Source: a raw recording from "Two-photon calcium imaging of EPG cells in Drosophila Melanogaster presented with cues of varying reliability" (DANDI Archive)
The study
The authors image EPG neurons, the head-direction (compass) cells of the fly central complex, in head-fixed flies walking on an air-supported ball, with a visual stripe and/or wind as direction cues. They ask how cue reliability shapes the head-direction signal, and how cues are combined and learned.

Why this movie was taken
It is one of many recordings, not chosen for what it shows. Adult female, fly 38 (60D05/GCaMP7f); wind is the only direction cue, in closed loop (it moves with the fly's own turns), before a block pairing stripe and wind. GCaMP7f brightens with calcium, a proxy for activity. The protocerebral bridge runs across the frame; each half maps the full circle of directions. Top: fluorescence, mean of 12 planes, so depth is lost. Bottom: same view, rise above each pixel's 20th percentile in this clip; steady signal is subtracted and leftover brain movement can show. In-plane motion corrected; view may be rotated or mirrored. 183 frames, 0 to 59.48 s, about 0.33 s apart (3 volumes averaged each). Scale not recorded. Ball record (sampled every 1.5 s): heading changes by about -178 degrees over 0-13.5 s, is nearly constant until about 51 s, then changes again, reaching -284 at 58.5 s.

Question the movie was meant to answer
Where along the bridge is EPG activity over time, and does its position change when the fly turns or stays still?

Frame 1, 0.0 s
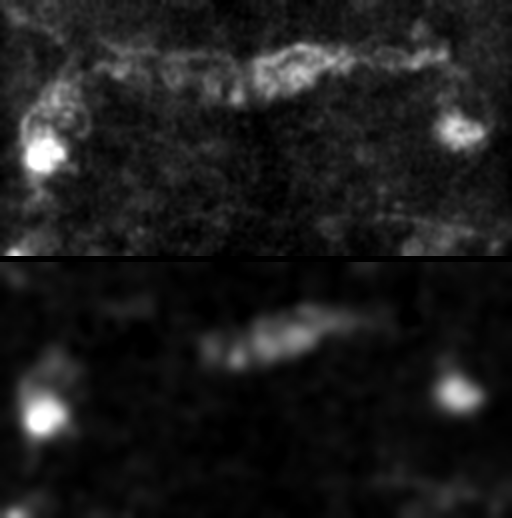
EPG neurons are the fly's compass cells: their dendrites tile the ring-shaped ellipsoid body, and their axons end in the glomeruli of the protocerebral bridge, the arched neuropil here. From other work, recurrent excitation and broad inhibition sustain one bump of activity on the ring. Each bridge half receives a copy of it, so two peaks should travel in the same direction along the bridge, wrapping from one end of a half to the other. Self-motion signals shift the bump, while sensory cues anchor it, here wind through ring neurons. The experiment tests whether the bump follows turning and holds when heading holds.

At the start, EPG axons are most active at both lateral ends of the bridge and around the midline, more strongly on one side of it, while the middle of each half is dim. This looks like four patches, but the innermost and outermost glomeruli of a half represent neighbouring headings, so it fits a single bump straddling the wrap point. The same patches stand out in the baseline-subtracted view, so this is calcium above each region's own low level, not just dense labelling. The faint arbors between them show that the quiet axons are present. The ball record says the fly is entering a turn, but one frame cannot show whether the bump is moving.

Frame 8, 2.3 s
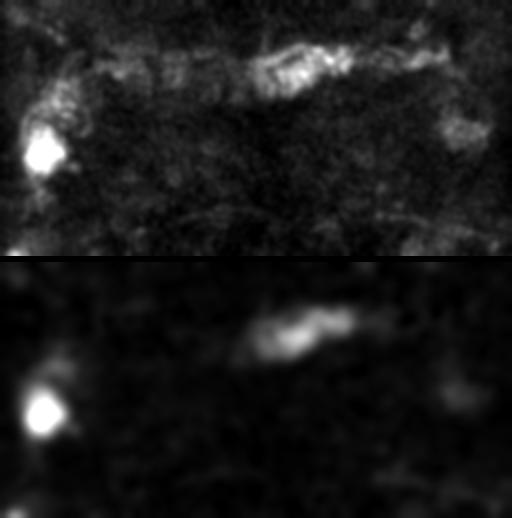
The EPG bump is moving off the wrap point, in the same direction along both halves of the bridge. In one half, axons at the lateral end lose calcium steadily, while those beside the midline brighten and their peak stretches outward into the next glomeruli. In the other half, the weak medial activity disappears and the lateral end stays strong. Four patches have thus become essentially two strong ones, with the faded lateral end only a remnant. This supports the single-bump reading: two copies are passing from the end of a half to its beginning.

The shift is gradual, and the bump's centre moves by about 30 to 45 degrees, up to one glomerulus. The ball turns only about 17 degrees by 1.5 s and hardly more by 3 s, so the bump moves somewhat ahead of the recorded turn. Uneven labelling along the bridge could exaggerate the shift; a correction toward the wind direction could also add to it. Turning signals relayed by PEN neurons probably excite EPGs on the bump's leading side while inhibition silences the trailing ones; closed-loop wind would move too, so the two drives cannot be separated here. GCaMP decay probably prolongs the fading. Tilt or defocus could dim one end, but would not readily explain this matched gain and loss.

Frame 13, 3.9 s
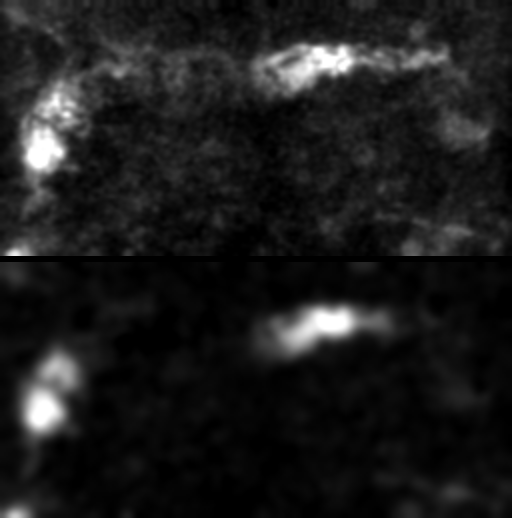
The EPG bump keeps moving in the same direction and has now cleared the wrap point. In the half where it has passed to the medial side, calcium falls in the axons nearest the midline while the next ones outward take over as the peak, and a weaker leading shoulder grows beyond them. That half's lateral end, the last trace of the bump's old position, fades almost to baseline. In the other half, the lateral-end axons dim slightly while their medial neighbours brighten steadily. One copy thus travels outward and the other inward, as expected if both report the same shift around the ring.

The handoff is graded: neighbouring EPGs are active together, so the bump slides rather than jumps, by roughly 25 to 35 degrees, less than one glomerulus at about 45 degrees each. The outward-moving peak sharpens and brightens late, between 3.3 and 3.9 s. The ball record also speeds up here, from about 2 degrees per second before 3.0 s to about 17 degrees per second by 4.5 s, so stronger PEN drive to the leading EPGs during faster turning is a likely cause.

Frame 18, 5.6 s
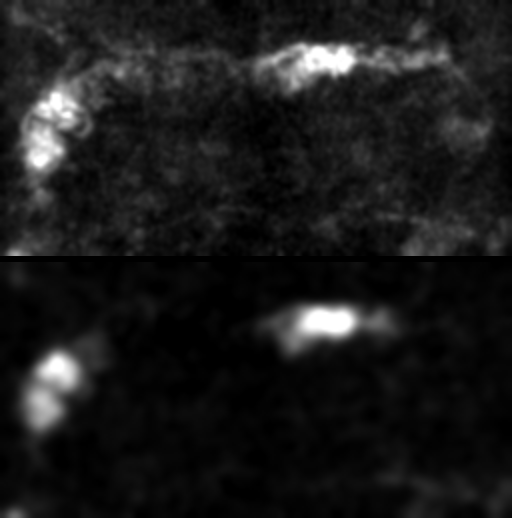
The EPG bump keeps sliding the same way, and in one half its peak now passes from the outermost glomerulus to the next one inward. These two glomeruli stand apart, so the handoff is clear: the outer axons lose calcium as their neighbours gain it, they are nearly equal by about 4.6 s, and the inner set then leads. A third, more medial group begins to rise faintly, marking the new leading edge.

In the other half, the trailing axons nearest the midline dim further while the peak stays in the same outer stretch, with a weak leading shoulder. This copy shifts mainly by losing its trailing flank, though display saturation may hide change within the peak.

Because both neighbours remain active, the bump's centre has probably moved less than a full glomerulus, compatible with the slow average turn. Intermediate headings are thus carried by the balance between adjacent EPG groups, probably tipped by PEN drive ahead and inhibition behind.

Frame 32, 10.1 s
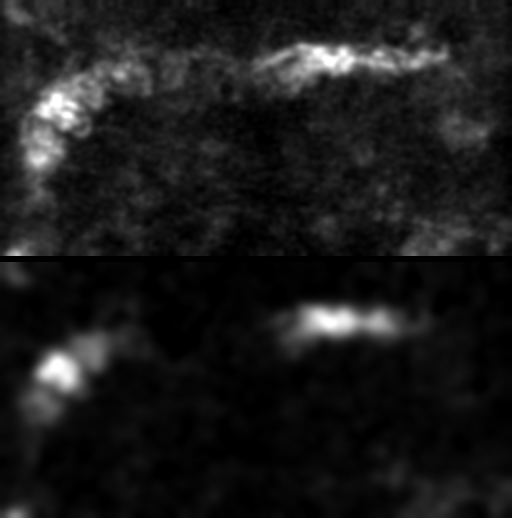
The EPG bump continues in the same direction but slowly and unevenly, mostly by shifting weight between its flanks. In one half, the second glomerulus from the lateral end stays the peak while the outermost one loses more than half of its signal. The next inward glomerulus wavers at first, then brightens clearly only after about 9.5 s, overtaking the trailing side. The other half matches this: its main peak stays put, its medial flank dims, and the next outward axons become a strong second peak late.

The timing follows the ball record. The fly hardly turns between 6 and 9 s, about 12 degrees, and the bump's centre nearly holds; then the ball turns about 44 degrees between 9.0 and 10.5 s, and both halves gain on the leading side. This near-simultaneous late gain suggests one push on the ring attractor rather than local change or tilt, probably PEN drive from the resumed turn, although the wind moves with it.

The centre advances by roughly half to one glomerulus over this interval, less than the roughly 55 degrees of turning, but it had moved ahead of the turn earlier. From the start to about 10 s, the bump has moved in all by roughly 90 to 120 degrees, comparable with about 125 degrees on the ball.

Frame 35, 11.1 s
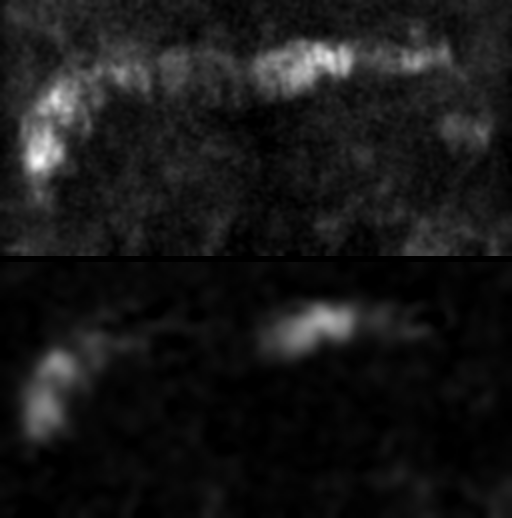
The EPG bump reverses, stepping back toward headings it had just left. In one half, the outermost axons, which had been fading for several seconds, regain calcium by 10.8 s and roughly equal their inward neighbour by 11.1 s, while the leading third glomerulus dims. In the other half, axons nearer the midline recover as the recently gained outer peak nearly disappears. Both copies therefore move back by less than a glomerulus, quickly compared with the earlier drift.

The ball does not explain this simply: it turns a further 38 degrees in the same direction between 10.5 and 12.0 s, so the step runs against the net turn. A counter-turn shorter than the sampling gap could have tipped the ring back through opposing PEN drive; wind input pulling the bump toward its anchored position could do the same.

The overall loss of signal at 11.1 s coincides with altered tissue texture, so brain movement in depth probably contributes and should not be read as weakening activity. The reversal begins at 10.8 s, before that disturbance, but only by about 10 degrees, so its later extent is uncertain.

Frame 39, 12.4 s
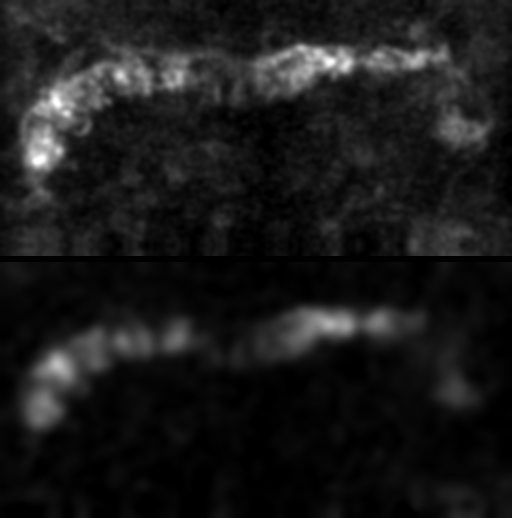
EPG activity first shrinks toward the trailing side of the bump, then spreads over much of the bridge, and the brain is moving during both changes. By 11.4 to 11.8 s one half is dominated by the outermost glomerulus, its inward neighbour having fallen sharply, while in the other half the peak sits closer to the midline. The halves match, as for a further backward step, but the tissue around the bridge then looks unlike any other moment of the movie, so the depicted depth differs and position is least certain here.

Between 11.8 and 12.1 s, as the tissue partly recovers its usual look, the second glomerulus recovers and three or so groups further inward light up almost together. By 12.4 s the second leads. The other half's peak moves outward with a new patch beyond it, and its lateral end also brightens weakly.

So many leading-side EPGs are active while trailing ones remain active, and the activity is much less concentrated than before. A fast forward turn is a poor explanation for the spread at 12.4 s, because the ball has nearly stopped by 12.0 s. A loosening of ring inhibition as walking ends could widen the bump; the depth shift could also exaggerate the spread, by bringing different arbors into view.

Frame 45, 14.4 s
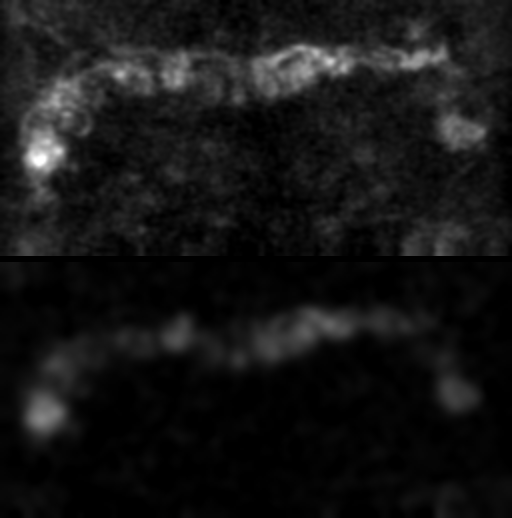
The broad EPG activity weakens and shrinks back toward the wrap point after turning has ended. In one half, the second glomerulus and the groups inward of it fade, while the outermost glomerulus holds its calcium and clearly leads by 14.1 s; one more medial group remains as a weaker patch. In the other half, the outer peak dims, leaving weak activity spread back toward the midline, and the lateral end persists. The centre of activity thus shifts backward in both halves, but it remains much broader than during the turn, so it is a poor readout of heading. The leading groups never took over.

The ball record is already nearly steady by 12.0 s and stays so. In other work, bump amplitude varies with angular velocity (PMC5440168), so declining self-motion drive could explain the dimming, with GCaMP decay smoothing it.

The residual activity now lies near the bump's position in the first seconds despite about 178 degrees of turning. This need not mean that the turn was ignored: the bump had moved forward roughly with the turn until about 10.5 s, and its position was lost as it reversed, spread and faded. The depth change at 11 to 12 s adds uncertainty.

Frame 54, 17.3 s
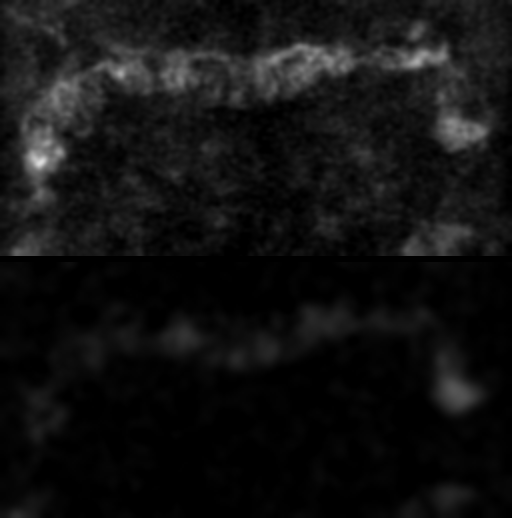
EPG activity is fading while the fly's heading holds nearly constant. In the half where the outermost glomerulus led, those axons lose calcium from about 14.4 s onward and sit near baseline by 17.3 s, with no inward neighbour taking over. The matching medial stretch of the other half dims too. A paired decline over nearly 3 s is probably slower than GCaMP7f decay alone, so EPG firing itself is likely falling. This strengthens the earlier idea that loss of self-motion drive at rest lowers ring activity.

Two weak sites remain: a more medial group in the first half, which flickers and then dims, and the opposite lateral end, which holds or brightens slightly. Because the trailing sites outlast the leading ones, the centre of what remains slides backward past the wrap point by a similar amount in both halves. This could be a weak bump drifting, but the activity is spread thinly over much of the bridge, so unequal fading of different EPGs would look the same. Tissue below the bridge also brightens slightly near that lateral end, so brain movement may contribute. Heading is now hard to read from the bridge, and wind alone is not visibly sustaining a strong bump.

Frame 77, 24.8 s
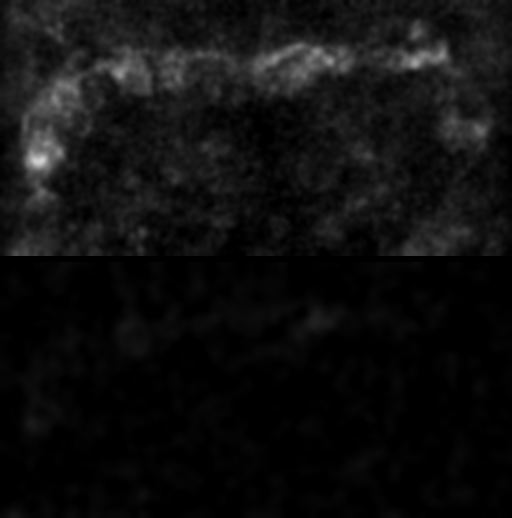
The EPG population falls to its quietest level so far and stays there while heading is nearly constant. The lateral end that still held calcium at 17.3 s drops sharply by 18.6 s and is almost at baseline by about 20 s, and the weak medial groups of both halves fade too. No neighbouring glomerulus takes over, which weakens the suggestion that these sites marked a backward shift across the wrap point. Tissue below that lateral end dims with it, so settling brain movement probably adds to the loss. The faint patches at 22 to 25 s are brief and too weak to count as a bump.

The ring is probably resting with little self-motion drive, and wind alone does not visibly revive it. However, this long still period probably sets the 20th-percentile baseline, so a weak, stationary bump would be subtracted away. In the raw fluorescence the opposite lateral end and the stretch near the midline remain bright, which could be residual activity or dense labelling. Heading memory may therefore persist unseen.

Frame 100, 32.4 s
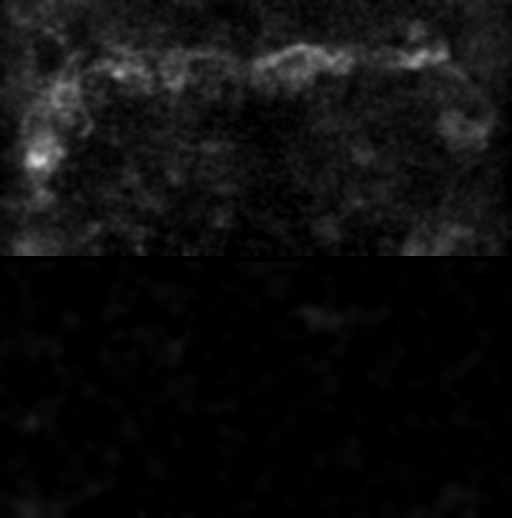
The EPG population stays quiet for most of another 7.6 s while the fly holds its heading, but a weak bump flickers up between 26.8 and 28.1 s. Axons at the lateral end of one half and those beside the midline in the opposite half brighten together for about 1.5 s, at roughly a tenth of their brightness during walking, while the tissue around the bridge does not. These sites are neighbours on the ring and are the pair that dominates when the bump lies just past the wrap point, so they fit two copies of one bump better than unrelated flicker. The signal then sinks back, and no glomerulus hands calcium on to a neighbour; the faint patch near the midline at 32.4 s comes with brightening of tissue below the bridge and is not reliable.

The ring is thus probably not fully silent at rest: recurrent excitation may hold a bump at very low amplitude, raised briefly by small changes in drive. From other work, the head-direction signal persists when the fly stands still in darkness (PMC9477501). Wind alone still does not sustain a strong bump.

The raw fluorescence pattern is fixed, and at least one of its bright patches, lateral in the second half, takes no part in this flicker, so uneven labelling or resting calcium contributes there.

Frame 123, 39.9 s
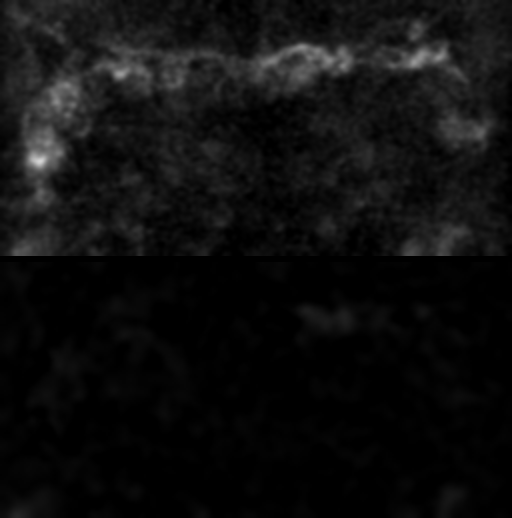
The EPG population remains nearly silent above baseline while the fly holds its heading, but faint paired activity returns a little further forward on the ring. At 35.3 to 35.6 s, the second glomerulus from one lateral end and the second stretch out from the midline in the opposite half lift weakly for two frames; from 36 to about 37.6 s almost nothing rises. From 38.6 to 39.9 s the same stretch beyond the midline brightens repeatedly, and the second glomerulus of the other half lifts more weakly at 38.6 s and then intermittently.

Tissue outside the bridge stays dim at 35.6 s and nearly so at 38.6 s, so these lifts are probably calcium, whereas at 39.9 s tissue brightens too and brain movement may contribute. The sites lie about one glomerulus forward of those that flickered at 27 to 28 s. A weak bump may therefore have drifted slightly at rest, as a ring with little turning input and noisy drive could do. The signals are too close to baseline to be sure, and wind direction has barely changed.

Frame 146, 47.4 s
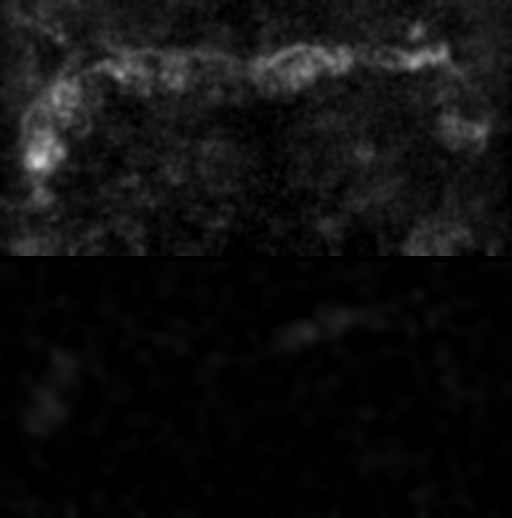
The EPG population stays quiet and no strong bump travels, but at 47.4 s two stretches of axons brighten faintly together. One is the lateral end of one half with its inward neighbour, the other the axons from the midline outward in the opposite half. Tissue below the bridge rises little with them, unlike at 39.9 s. The lift lasts only one or two frames, building weakly in the frames before.

This is the same neighbourhood of the ring that flickered at 27 to 28 s and around 39 s, and its centre lies between those two. Repeated pairing of matching sites strengthens the parked-bump idea: two copies of one weak bump should fluctuate together, whereas uneven labelling alone would not. The support is still limited, because the lateral end also flickers with no clear partner at 42 to 43 s and both sites are silent at 44.8 and 46.1 s.

If real, recurrent excitation may be holding a low-activity bump roughly in place, wandering by up to a glomerulus or two, with small changes in drive lifting it briefly. Heading is still nearly constant, so the rise cannot be tied to turning.

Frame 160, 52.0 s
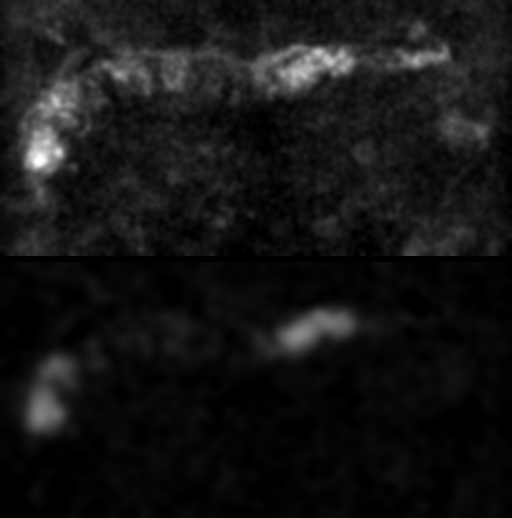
The EPG bump switches back on in place just as the fly begins to move again. The ring stays near baseline until 51.3 s. By 51.6 s, axons at the lateral end of one half and its inward neighbour have begun to rise, together with those from the midline outward in the opposite half, and by 52.0 s they have brightened strongly. Heading has changed by only about 4 degrees between the 51.0 and 52.5 s ball samples, so the bump returns before any large turn is recorded. Both sites also brighten in the raw fluorescence. The brain does start to shift toward its walking position at this point, but tissue below the bridge hardly brightens, and movement would not pick out just these two sites.

These sites rose faintly together at 27 and 47.4 s. This strengthens the parked-bump idea and shows that labelling alone does not explain them. The other raw-bright patch barely changes, so it probably does reflect labelling or resting calcium. The bump lies close to where activity was centred at about 14 s, and roughly a glomerulus behind its last clear position near 10.8 s.

Renewed self-motion drive probably amplified a weak bump held by recurrent excitation. Alternatively, a nearly silent ring could have been re-ignited at the same place by wind, whose direction had barely changed during the pause.

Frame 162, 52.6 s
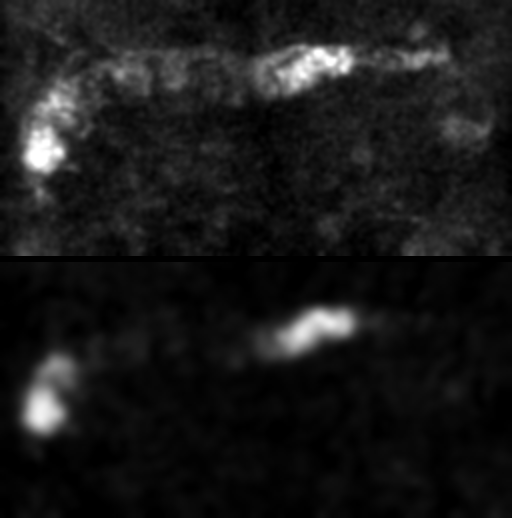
The EPG bump strengthens in place: the ring gains activity without yet moving its heading estimate. The lateral end of one half and the stretch from the midline outward in the other brighten together, most steeply by 52.3 s. The rest of the bridge stays near baseline, so this is selective amplification rather than general arousal of all EPGs. Renewed self-motion drive, reinforced by recurrent excitation and sharpened by broad inhibition, would probably do this; slow GCaMP accumulation may stretch the rise. The ball has turned only about 4 degrees by 52.5 s, so the bump is being rebuilt before it has a turn to follow.

By 52.6 s the weight within the bump changes slightly. The outermost glomerulus keeps gaining while its inward neighbour gains little, and in the other half a faint fringe grows toward the midline. Both could hint at a small backward shift, but the bump's centre moves by no more than about 10 degrees from frame to frame and the outer part of the midline patch also stays strong, so this is not clear travel.

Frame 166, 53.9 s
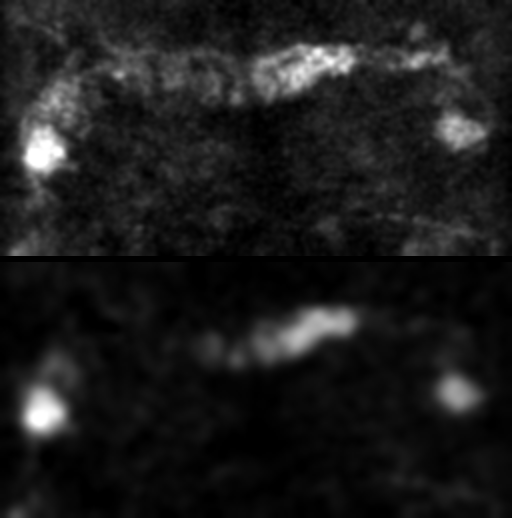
The EPG bump moves backward onto the wrap point, after first holding still. Until about 53.3 s the glomerulus inward of the leading lateral end regains a little calcium and the midline patch stays strong, so the backward hint at 52.6 s did not persist then. By 53.9 s that inward glomerulus and the outer part of the midline patch have dimmed, while the opposite lateral end, only faintly up at 53.6 s, switches on sharply, and weaker patches appear across the midline. The outermost glomerulus stays bright, so the bump now straddles the wrap point, much as at 0 s.

The ball supports a real turn: heading swings back by about 51 degrees between 52.5 and 54.0 s, opposite to the first turn, and the bump steps back by about 30 to 50 degrees, most of it within 0.3 s. Direction and size agree, so PEN drive from this counter-turn probably moved the ring, although closed-loop wind swings at the same time and could contribute. Matched recruitment in both halves argues against a depth shift, though some tissue below one lateral end also brightens slightly.

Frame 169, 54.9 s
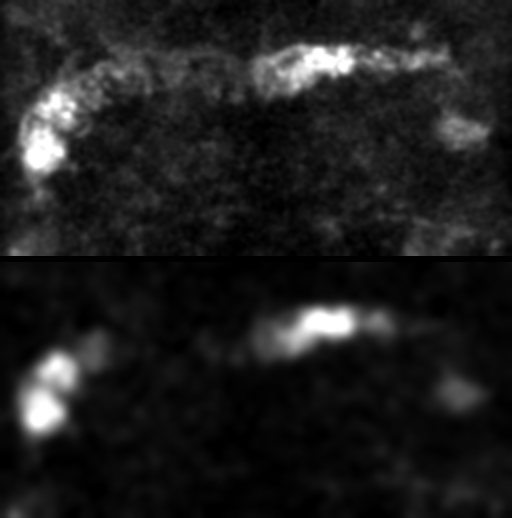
The EPG bump pauses astride the wrap point, then steps forward, now in the direction it drifted during the first turn. Until 54.3 s the recently recruited lateral end still gains calcium, and it eases only slightly by 54.6 s, as the second glomerulus at the opposite end begins to rise. By 54.9 s the recruited end has dropped sharply and the weak patches across the midline have largely faded. The second glomerulus is bright with a faint third beyond it, while the other half's medial peak intensifies on its outer side and recruits the next axons.

Unlike the widening near 12 s, trailing axons fall as leading ones rise, so this is real travel, by about 50 to 75 degrees from 54.3 s, or one to two glomeruli. The ball turns forward by about 92 degrees between 54.0 and 55.5 s, after its swing the other way, so the bump reverses when the fly reverses. PEN drive from this brisk turn, with inhibition silencing the trailing flank, probably caused the step; wind moves with the turn and may help. Matched gains and losses argue against tilt.

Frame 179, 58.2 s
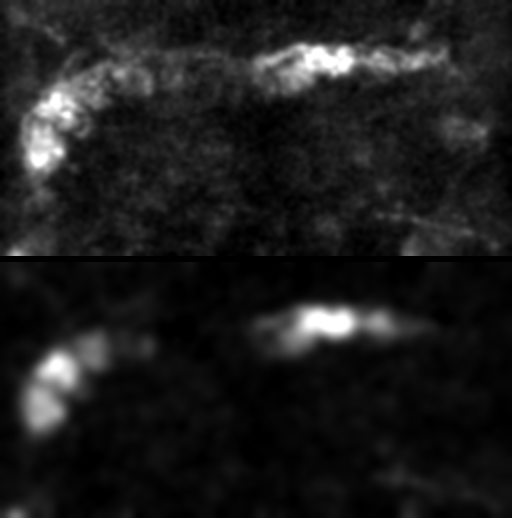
The EPG bump finishes leaving the wrap point, largely holds for about 2 s, then steps forward again. The recently recruited lateral end fades to a low level by about 56.5 s, a tail that GCaMP decay probably prolongs. At the opposite end, the outermost glomerulus dims to near parity with its inward neighbour at 56.5 to 57.2 s, then regains the lead clearly by 57.8 s while the third dims, so the bump eases back slightly. By 58.2 s the second glomerulus leads, the third brightens and a fourth appears faintly; in the other half, the midline flank dims as axons beyond the main peak brighten. This matched transfer is real travel, about half a glomerulus or somewhat more, again in the direction of the first drift.

The pattern fits the ball record. Heading is nearly level between 55.5 and 57.0 s, turning back by about 14 degrees, and then swings forward by 72 degrees before 58.5 s. PEN drive from the renewed turn probably tipped the balance, with wind perhaps helping. At 58.2 s the bump is still less than a glomerulus from where it reappeared, although heading has probably moved further; it is in mid-step, so lag cannot be separated from under-following here.

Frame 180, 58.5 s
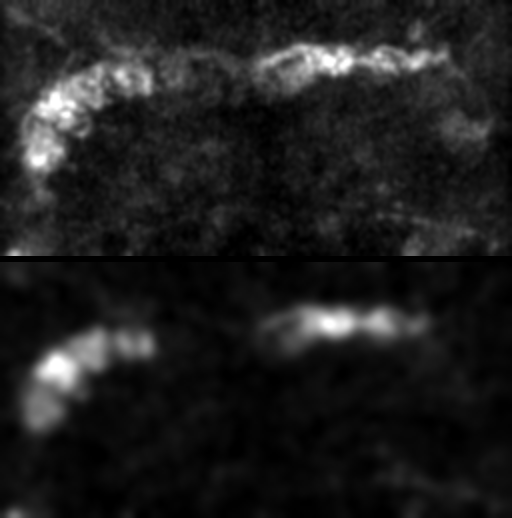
The EPG bump continues its forward step, and quickly: within one 0.33 s frame, activity moves further along both bridge halves. In one half the outermost axons lose more calcium while the second glomerulus stays the peak, the third brightens modestly and the group beyond it, faint at 58.2 s, lights up clearly. In the other half the midline flank and the main peak dim, the next outward patch gains, and a further one appears at its edge. The bump's centre moves by about 20 degrees in this frame.

The matched gain ahead and loss behind fits real travel better than tilt, or than the widening near 12 s, when the trailing side stayed active. The peaks have not yet changed place, though, so the front is running ahead. The ball turns forward by about 72 degrees between 57.0 and 58.5 s, so brisk PEN drive probably recruits leading EPGs faster than GCaMP clears from trailing ones, and volume averaging would add to the spread.

